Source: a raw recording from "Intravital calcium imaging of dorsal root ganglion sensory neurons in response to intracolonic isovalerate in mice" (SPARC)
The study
The authors image the L6 dorsal root ganglion, exposed by laminectomy, in live isoflurane-anaesthetised NaV1.8-GCaMP6s mice of both sexes on a confocal microscope. Isovalerate (200 μM) is delivered into the colon through a rectal catheter; in a separate group alosetron, a 5-HT3 receptor antagonist, is given 10 minutes earlier.

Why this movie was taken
It is one of many recordings collected to compare neuron activity at baseline and after isovalerate, with or without alosetron; this mouse is in the isovalerate enema group. Nobody chose this recording for what it shows, so it may be uneventful. Single grey panel: GCaMP6s in NaV1.8 neurons, brighter when calcium rises. 371 frames, 0 to about 376 s, roughly one per second; 1.66 µm per pixel. The enema time and the protocol step covered are not recorded, so the file may or may not include delivery. Whether frames are single planes or projections is not stated. Images are lightly smoothed, gamma 0.7, one contrast throughout; movement is not corrected, so shifts or focus changes can alter brightness.

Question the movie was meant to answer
Does the calcium signal of individual neurons change during the recording, and if so in which cells, when and how?

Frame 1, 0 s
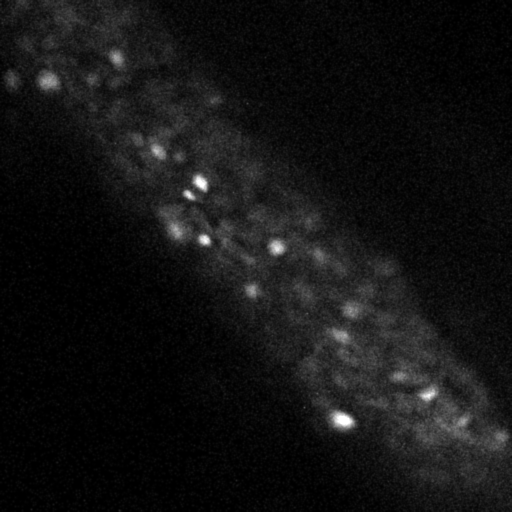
The L6 dorsal root ganglion houses the cell bodies of sensory neurons, each linked by one split axon to a peripheral target and the spinal cord. The NaV1.8 neurons carrying GCaMP6s are mostly nociceptors. When a spike invades the soma, voltage-gated calcium channels open; GCaMP6s brightens within a fraction of a second and fades over seconds, so it reports bursts better than single spikes. In mice, L6 receives pelvic-nerve colonic afferents, but they are a minority among neurons serving skin, muscle and other organs. From other work, isovalerate, a bacterial fatty acid, activates the receptor Olfr558 on enterochromaffin cells; these release serotonin, which excites nearby afferent endings through 5-HT3 receptors, the step alosetron blocks. Whether isovalerate has reached the colon here is unknown.

At this moment the ganglion, a diagonal band of tissue, looks mostly quiet: many somata glow only faintly, while roughly a dozen scattered neurons stand out, the strongest on the ganglion's lower edge and in a small cluster mid-ganglion. Those cells may be firing, but high GCaMP6s expression, raised resting calcium from surgical injury, or simply lying in focus would look the same. Only a rise and fall in one cell while its neighbours hold steady will identify activity.

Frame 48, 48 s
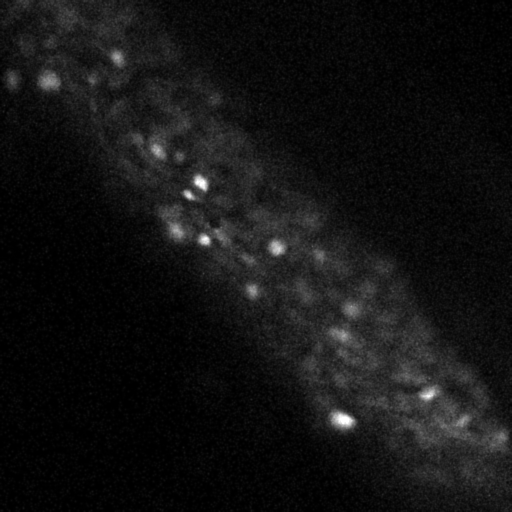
Several nociceptors fire brief, separate bursts in these 48 s while most of the ganglion stays at rest. The clearest is a small neuron in the lower half: its calcium signal more than triples within about a second at 36 s and is back near rest by 44 s, while the tissue around it stays level. That fits spikes opening voltage-gated channels, then calcium being pumped out as GCaMP6s releases it. A small neuron beside the bright soma toward the lower end is already fading at 0 s, nears rest by 10 s and flares again at 25 s, so the early fading was probably the tail of a burst. A neuron below the mid-ganglion cluster flares at 3 s, another in the lower half at 22, 32 and 41 s, and one beside the bright soma just below the cluster at 20 and 34 s.

The brightest somata, on the lower edge and in the cluster, show no such transients, so high GCaMP6s expression or chronically raised calcium suits them better, although steady tonic firing could also hold the signal up. The bursts are staggered and each cell's target is unknown, so nothing here points to a colonic response.

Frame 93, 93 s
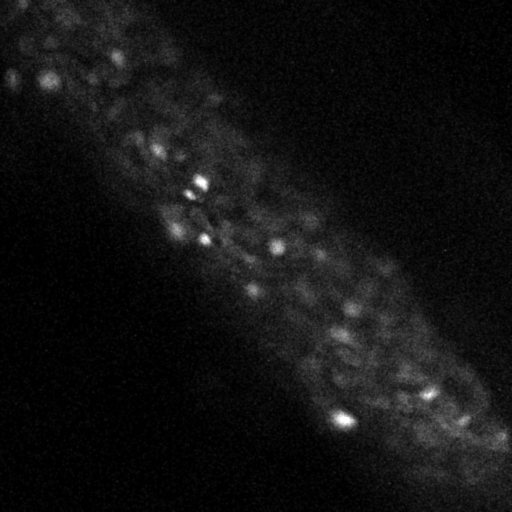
A few neurons keep discharging in short bursts against a resting majority. The neuron between the bright lower-edge soma and the bright soma toward the lower end fires two closely spaced bursts, roughly doubling its signal at 49 and 52 s and nearing rest by about 56 s. The cell that was fading at 0 s flares again at 68 and 84 s, and the neuron beside the bright soma just below the mid-ganglion cluster at 54 and 78 s, each decaying within seconds. At 90 s a further neuron close beside the bright lower-end soma rises about 2.5-fold within two seconds, and at 91 s one at the ganglion's upper end more than triples; both are falling by 93 s.

These changes stay within single cells while immediate neighbours hold, so firing explains them better than tissue moving through focus. In other work about 8% of L4 neurons in saline-treated controls were spontaneously active (PMC11017743), so scattered discharge need not mean a stimulus. The bright somata still show no transients, which keeps high sensor expression or raised resting calcium the likelier reading. Whether any of these bursts is colonic cannot be told.

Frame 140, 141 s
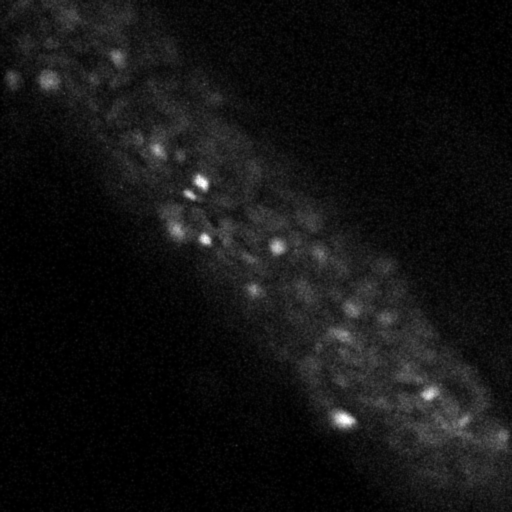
Discharge continues in a scattered set of neurons, and several of them repeat. The neuron close beside the bright soma toward the lower end fires a second burst: its signal triples between 95 and 100 s and is near rest by about 104 s, while that soma barely changes. The cell between the two bright lower somata flares at 101 and 136 s, the one that was fading at 0 s at 117, 127 and 131 s, and the one beside the bright soma just below the mid-ganglion cluster at 103, 122 and 127 s. A neuron near the upper edge of the lower half doubles at 108–112 s, and weaker flares appear at the upper end around 103–117 s.

A small-to-medium neuron in the lower half is also probably firing intermittently: it stands out at 110 s, briefly at 134 s and again by 141 s, while the brighter soma beside it holds. Its signal is weaker, so focus remains a possible contributor. Repeated rises and falls lasting seconds fit short spike bursts and clearance. The cells keep their own timing, which looks more like spontaneous or irritation-driven discharge than one recruited population, but their targets are unknown.

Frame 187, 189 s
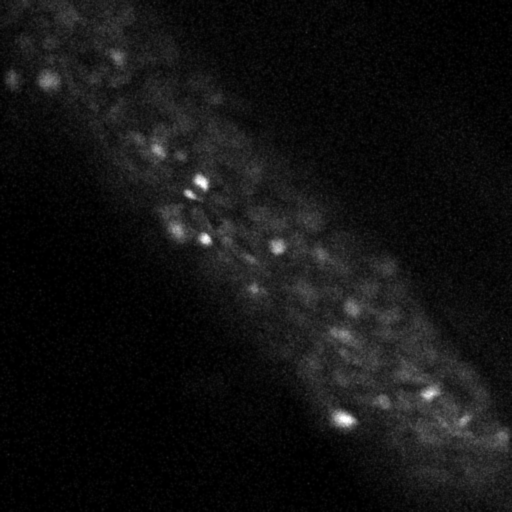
The neuron between the bright lower-edge soma and the bright soma toward the lower end now fires a cluster of bursts. After a single flare at 143 s it rises at 173, 177, 180–183 and 189 s, and its calcium falls toward rest between most peaks, so repeated spike bursts, not slow clearance, keep it visible for about 16 s. Both bright somata hold steady.

It is not alone. The neuron beside the bright soma just below the mid-ganglion cluster, nearly 0.4 mm away, flares at 171, 175 and 180 s, and the cell that was fading at 0 s more than doubles at 175 s. Near-coincident bursts in distant cells could reflect shared peripheral input, but with several irregularly firing neurons some overlap is expected by chance. Elsewhere, a neuron below the cluster flares at 149 s and one at the ganglion's lower tip brightens repeatedly from 148 to 162 s.

The intermittent lower-half neuron peaks at 143 s and fades by 149 s, which fits a burst ending. Most neurons remain at rest. Without the enema time, a colonic origin cannot be assigned or ruled out.

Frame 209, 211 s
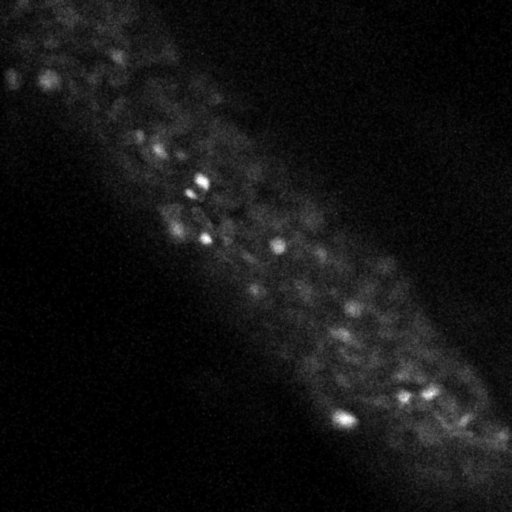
A neuron beside the bright soma toward the lower end is firing strongly. It sits at rest through 209 s, then its signal more than quadruples by 211 s and nearly matches that soma, which barely changes. A rise within about two seconds fits rapid calcium entry through voltage-gated channels. This is the neuron that burst at 90 and 100 s, so it fires intermittently. It is not the one that was fading at 0 s, a separate soma about 35 µm away, which also brightens at 211 s, more weakly.

A small neuron above the mid-ganglion cluster has been gaining calcium since about 205 s and has roughly doubled by 211 s while the soma touching it holds. The cell between the two bright lower somata returns to rest by 194 s, about five seconds after its burst at 189 s, a normal clearance time that needs no focus change. The neuron beside the bright soma just below the cluster flares once, at 193 s. With two or three cells rising within a few seconds, shared drive is possible, but most of the ganglion stays at rest and the trigger is unknown.

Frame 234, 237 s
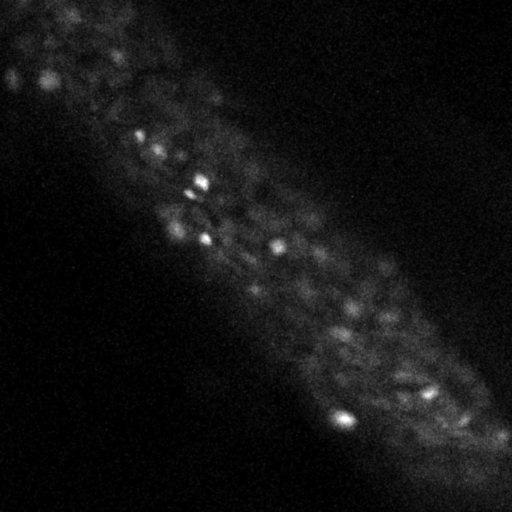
The neuron beside the bright soma toward the lower end is firing in repeated bursts. Its signal stays high from 211 to 215 s, falls by 218 s, rebounds weakly at 221 s, nears rest by 227 s, jumps again at 228 s, holds to 232 s and is largely cleared by 237 s, while the adjacent soma stays bright. Rises within one or two seconds followed by decay over several seconds fit calcium entering during spikes, then being pumped out as GCaMP6s releases it. The single-cell pattern makes focus drift an unlikely explanation.

The small neuron above the mid-ganglion cluster is active too, and in a different way. It jumps at 214 s, dips at 217 s, then holds a plateau at almost four times its resting signal from about 224 s through 237 s, while the soma touching it changes little. Sustained firing probably keeps calcium entering. Separately, the cell that was fading at 0 s flares at 227 s, the lower-half intermittent neuron at 228 s and again by 237 s, and single cells near the upper end at 224 and 231 s. Several neurons are thus active within half a minute, though on their own schedules, and whether this is spontaneous or evoked is unknown.

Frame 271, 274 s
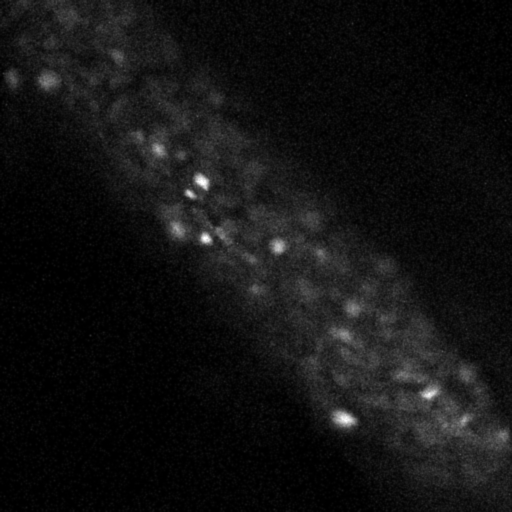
The small neuron above the mid-ganglion cluster is clearing a calcium load as its firing ends. Its plateau lasts to about 248 s, falls with a brief rebound at 257 s, and by 263 s most of the signal is gone, leaving a slow tail at 274 s; the soma touching it barely changes. The stepped fall suggests firing tapered off in stages. The tail may also reflect mitochondria slowly releasing calcium taken up earlier, which matters more after large loads.

Other neurons fire short bursts meanwhile. One at the ganglion's upper end more than triples at 242 s and decays within several seconds. The neuron beside the bright soma just below the cluster flares to about three times rest at 250 s and again at 274 s; that soma holds steady, so these are bursts in one cell, not movement. The cell that was fading at 0 s flares at 238, 267 and 273 s, and a neuron at the upper edge near the lower end brightens within about two seconds at 274 s. The repeat burster beside the lower-end soma is silent after about 240 s. Activity remains scattered over a resting majority, without clear shared recruitment.

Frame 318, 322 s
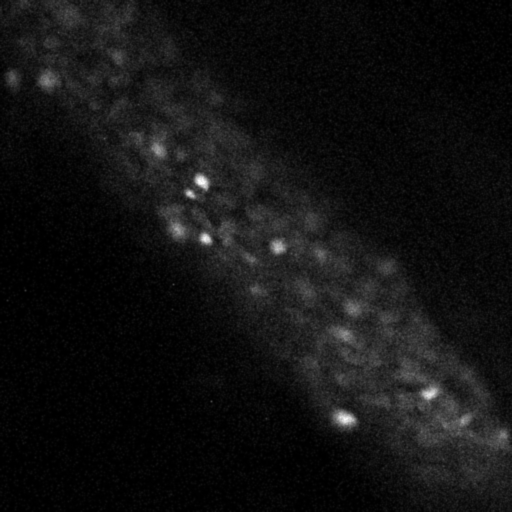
The small neuron above the mid-ganglion cluster fires again. Its signal roughly doubles at 293 s and is largely cleared by about 300 s, much faster than after its long plateau, so the earlier slow decline probably reflected prolonged firing and a larger calcium load more than sluggish clearance in this cell. A second neuron touching the same bright soma rises about 2.5-fold at 292 s, and a third farther down the ganglion doubles at 294 s. Their near-coincidence could reflect shared input, but one occurrence cannot exclude chance.

The upper-edge neuron near the lower end has ended its brief burst: it peaks at 274 s and is at rest by about 278 s, while the bright soma nearby holds, as a real transient would. The cell that was fading at 0 s more than doubles at 277 s. At 304 s the neuron beside the bright soma below the cluster and the one between the two bright lower somata both flare, though they lie nearly 0.4 mm apart. Upper-end cells flicker at 302, 314 and 318 s. The repeat burster gives no strong flare. Most neurons remain at rest, so no large recruited population is seen.

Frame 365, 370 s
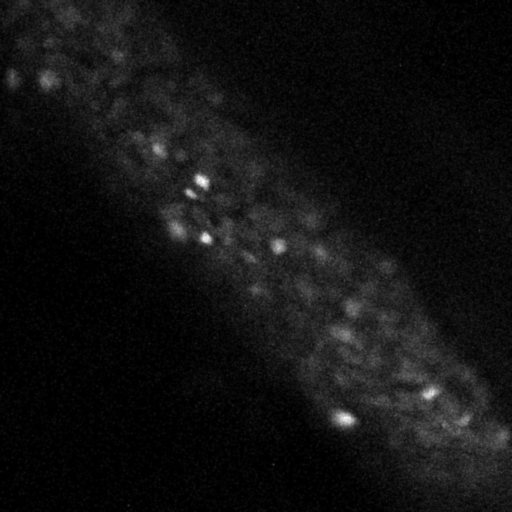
Three familiar neurons fire again before the recording nears its end. The one beside the bright soma just below the mid-ganglion cluster gives its strongest burst at 337 s, more than tripling its signal within about a second and clearing in a few seconds. The cell that was fading at 0 s rises about 2.5-fold at 350 s, and the neuron between the bright lower-edge soma and the lower-end soma fires two bursts, at 354 and 356 s, the second nearly tripling its signal before it returns to rest by 362 s. Their neighbours hold steady, and all three have burst many times before, so intermittent firing is far likelier than cells drifting through focus.

The repeat burster, the neuron above the cluster and the upper-edge neuron show no new flare. The brightest somata have shown no transients in six minutes, favouring high GCaMP6s expression or raised resting calcium, although the lower-edge soma has slowly dimmed. Weak flickers continue in cells near the upper end and below the cluster. Overall, scattered neurons fire irregular bursts, probably spontaneously or from surgical irritation; without the enema time, a colonic contribution cannot be excluded.

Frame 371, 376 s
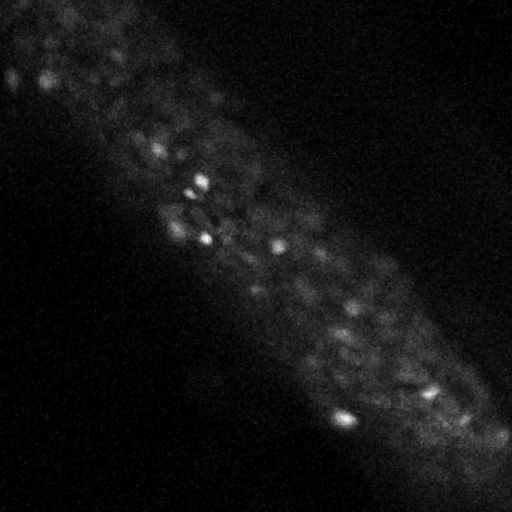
The ganglion stays at rest through its last six seconds: no neuron shows a calcium rise that stands out from its neighbours. Viewed second by second, the bright somata on the lower edge, in the mid-ganglion cluster and toward the lower end stay nearly level. GCaMP6s would show separate bursts as rises and partial decays at this sampling, so these cells are not bursting now; high sensor expression or raised resting calcium remains likelier, although fast, regular firing could still blend into a plateau.

The neurons that burst repeatedly, beside the lower-end soma, between the two bright lower somata and just below the cluster, are all silent here. That says little, because each has often rested for ten seconds to more than a minute between bursts. No late recruitment appears, but six quiet seconds cannot separate a pre-enema baseline from a ganglion whose visible neurons did not respond.

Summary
L6 dorsal root ganglion nociceptors carry signals from skin, muscle and viscera, including some from the colon. When spikes invade the soma, calcium enters through voltage-gated channels, GCaMP6s brightens, and clearance dims it. Through 376 s most neurons stayed at rest, but about 20 gave brief calcium transients, many repeatedly, from the first seconds to about 360 s. Three fired irregular bursts throughout: one beside the bright soma just below the mid-ganglion cluster (about 16 flares), one between the two bright lower somata (about 12), and the neuron already fading at 0 s near the lower-end soma (about 14). The strongest, close beside that soma, burst at 90 and 100 s, then at 211–215 and 228–232 s with a smaller rebound at 221 s. A small neuron above the cluster held a plateau from about 224 to 248 s, cleared, and flared again at 293 s. A lower-half neuron flared once, more than tripling at 36 s. The brightest somata showed no transients, favouring high sensor expression or raised resting calcium.

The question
Yes: the signal of individual neurons changed, in scattered cells. Most flares rose within one to three seconds and fell by half within two to five, in one cell while its surroundings changed little, so firing explains them better than movement. Weaker flickers, as in the lower-half neuron of 110–143 s, are less certain. Activity was present from the start; more cells were active around 220–250 s than in most other periods, but this barely exceeds chance, and there was no lasting shared recruitment. A recording from another mouse in the isovalerate group shows similarly scattered transients. Without the enema time or a record of each cell's target, the movie cannot say whether any discharge was colonic, spontaneous or caused by surgery.

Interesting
1. Some steady bright somata dim slowly: one below the cluster loses about half its signal, one near the upper end about 70% and the lower-edge soma at least a third, while the lower-end soma and the cluster change far less. These cells may be recovering from calcium loaded during surgery; drift out of focus or uneven bleaching is at least as likely. Confidence is low. Z-stacks with a calcium-insensitive red reference would separate these.

2. The neuron above the cluster took about 12 s to lose half its signal after its long plateau, but only about 5 s after its flare at 293 s. Within one cell, clearance may depend on firing history, as longer firing loads mitochondria. Confidence is moderate that the two decays differ, low for the cause. Evoking short and long spike trains, with and without blocking mitochondrial uptake, would test this.

3. Two neurons nearly 0.4 mm apart, below the cluster and between the bright lower somata, tended to burst within seconds of each other (near 50, 102, 171–193 and 304 s): 8 of 16 bursts of the first, against about 4 expected by chance. They may share a peripheral target or a rhythmic stimulus such as visceral contraction. Confidence is low, since the pair was picked after seeing the data. Longer recordings with colonic retrograde labelling and a nerve block would test it.

